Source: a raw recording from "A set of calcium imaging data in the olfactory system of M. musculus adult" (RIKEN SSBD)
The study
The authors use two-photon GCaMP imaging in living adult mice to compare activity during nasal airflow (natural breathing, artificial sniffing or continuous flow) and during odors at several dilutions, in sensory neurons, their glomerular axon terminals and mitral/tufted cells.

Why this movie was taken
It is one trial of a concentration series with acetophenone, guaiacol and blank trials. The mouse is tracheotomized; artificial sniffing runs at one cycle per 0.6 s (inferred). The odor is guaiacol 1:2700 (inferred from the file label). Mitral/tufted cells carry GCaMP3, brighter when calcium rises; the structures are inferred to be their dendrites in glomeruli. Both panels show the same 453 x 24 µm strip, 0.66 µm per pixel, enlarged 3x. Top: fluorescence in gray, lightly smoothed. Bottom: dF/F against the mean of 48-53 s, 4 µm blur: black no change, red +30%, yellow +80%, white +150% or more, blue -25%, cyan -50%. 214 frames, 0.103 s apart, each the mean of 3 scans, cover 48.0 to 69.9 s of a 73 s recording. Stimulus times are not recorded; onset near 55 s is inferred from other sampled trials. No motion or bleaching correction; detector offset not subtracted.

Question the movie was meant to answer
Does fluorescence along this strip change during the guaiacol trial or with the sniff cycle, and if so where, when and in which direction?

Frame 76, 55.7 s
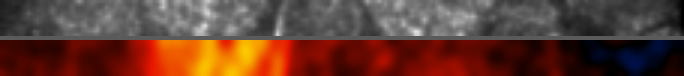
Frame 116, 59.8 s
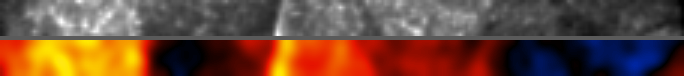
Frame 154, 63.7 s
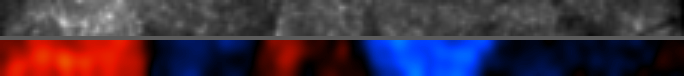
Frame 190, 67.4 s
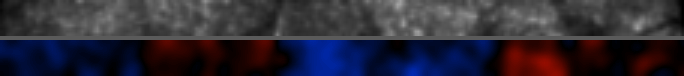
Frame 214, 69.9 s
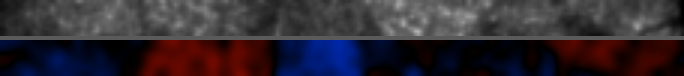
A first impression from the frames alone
One glomerulus flips from excitation to rhythm-free suppression within about a second, then regains its sniff rhythm. This glomerulus is about 60% above its mean during the 61.3 s event, below its mean by 62.0 s and about 26% below by 63 s. It stays there without a sniff swing while neighbouring glomeruli stay raised or regain rhythm. Its bright processes nearly vanish in the raw signal and later return in place. Because the level is lower than the pre-odor troughs, airflow-driven and tonic calcium seem to be removed as well as the odor response. Known mechanisms include sensory neuron adaptation or depolarization block, presynaptic GABA-B inhibition and direct inhibition of the tufts; which one acts here is inference.

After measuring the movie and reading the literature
One glomerulus falls silent just after odor ends
In one odor trial in a live mouse, one excited patch of the brain's smell center dropped well below its resting level about when the odor probably ended, nearly lost its rhythm with the airflow for some three seconds, then slowly regained both while neighboring patches kept following the airflow; why is not known.

What could not be tested comes first. There is no second guaiacol trial at any dilution, no recording of sensory terminals or valve times, no blocker and no 3D motion correction. The event is therefore 1 glomerulus in 1 guaiacol trial, and its cause is open.

Before odor, the brightest glomerulus follows each artificial sniff. During guaiacol it rises about 45% and keeps the rhythm. After a last large response at 61.4 s it falls with a time constant of 0.45 s. From 62.2 s until about 66 s whole sniff cycles lie below its lowest pre-odor trough. Depth is about -41% in the gray panel and -33% in the color panel, not -26%; in the color panel it passes the old troughs only slightly. Rhythm is 12% of baseline, against a lowest value of 0.70 in 450 pre-odor windows and 0.63 in 390 blank windows; all 10 subregions show it. Level and rhythm then recover over about five seconds, in the same bright processes.

Neighbors keep 75-97% of their rhythm, sniffing continues, borders are sharp and the image shifts by about 0.1 um. Rhythm falls more than brightness, so dimming or detector offset cannot produce it. Frame averaging and smoothing act on the whole strip.

The other movies both help and limit the claim. The blank moves the level of this glomerulus (up about 70% near 55 s, -20% after 62 s) but spares its rhythm. Another glomerulus, G6, collapses at offset after acetophenone 1:2700 and 1:8100, not 1:100. In all, 3 of 7 glomeruli still excited late in the odor collapse. Silence is not special to offset: G4 is silent from acetophenone onset and G5 goes silent during acetophenone, each in 3 of 3 trials, while G2 loses rhythm during guaiacol and regains it at offset.

So it is supported that airflow-driven and resting calcium are lost along with the odor response. The mechanism is not. Loss of input through sensory adaptation (about 40%) fits the reduced glutamate seen with tuft suppression (PMC8059884). Circuit inhibition (about 38%) fits the brightening of another glomerulus in all 3 collapses, though G3 also brightens without a collapse at 1:100. The missing collapse at 1:100 and nerve-block data in rats (PMC3166066) speak against a purely peripheral account. GABA-B is unlikely (PMC8578712).

Suppression below baseline is known; PMC8059884 is the nearest paper opened. A multi-second loss of airflow rhythm in one glomerulus after odor is what I did not find in print, but the likely source paper (Iwata et al. 2017) was not readable and may plot it.

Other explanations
1. Circuit inhibition of tufts or local excitatory cells; about 38%. For: in all 3 offset collapses another glomerulus brightens then (guaiacol G1 +0.93 to +1.44; acetophenone 1:2700 G1 -0.06 to +0.25 and G3 +0.05 to +0.25; 1:8100 G3 +0.04 to +0.39). APV+NQBX abolishes suppressive responses in PMC8578712. Against: G3 also brightens at acetophenone 1:100 (+0.04 to +0.30) without G6 being silenced; the brightening may instead be release from inhibition; PMC8059884 finds little evidence for suppression without glutamate loss.
2. Presynaptic GABA-B inhibition; about 7%. Against: tuft suppression survives GABA-B block (PMC8578712).
3. Receptor-level inhibition by residual odor; about 8%. For: acetophenone holds G4 silent (level -0.43 to -0.58, rhythm 2-6%) in 3 of 3 trials. Against: guaiacol excites G4.
4. Valve or flow change alone; about 3% as full cause. The blank raises G4 by about +0.7 near 55.3 s, gives small transients in G1 and G2 at 61.5 s, and G4 then dips to -0.20. It may contribute to the level, but rhythm stays at 75%.
5. Focus, motion, bleaching, averaging; under 2%.
6. Depolarization block; about 2%. Calcium falls at stimulus end, below baseline.

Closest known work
Nearest, passages read: PMC8059884: mitral/tufted calcium suppression below baseline with matching glutamate suppression, possibly from sensory adaptation, receptor inhibition or lost external tufted drive. Same: glomerular suppression below baseline. Differs: its window runs from odor onset to 0.5 s after offset; passages read do not describe a multi-second post-offset loss of airflow rhythm. That loss in an identified glomerulus is what is left as new, subject to the unread source paper.
PMC8578712 (passages read): tuft suppression survives GABA-B block, is abolished by APV+NQBX; no offset switch in passages read.
PMC7335155 (passages read): antagonism between odors in sensory neurons; not post-odor silence.
PMC7378796 (passages read): airflow-locked activity in sensory and mitral/tufted cells; no post-odor loss in passages read.
PMC3166066 (passages read): nerve block in rats leaves spontaneous mitral/tufted firing and its respiratory locking unchanged.
PMC4672005, PMC3610170 (passages read): adaptation and sniff-based responses; no matching offset loss in passages read.
PMC4585128, PMC8474650, PMC5719977 (abstract openings only): habituation and adaptation.

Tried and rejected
Motion or focus: rejected in plane by registration and by sharp borders; 3D correction was not possible. Sniff pause: rejected by continuing G5/G6 peaks. Duplicates and saturation: none. Uniform dimming or detector offset: rejected, since amplitude falls more than mean. Averaging of 3 scans and smoothing: applied to the whole strip, and neighbors keep rhythm. Excerpting 48.0-69.9 s: cannot create the event, but hides later recovery of glomeruli still silent at the end. Baseline choice changes depth, not loss of rhythm. Trial 11 refused. A final offset search was refused (quota), so the literature check is incomplete.

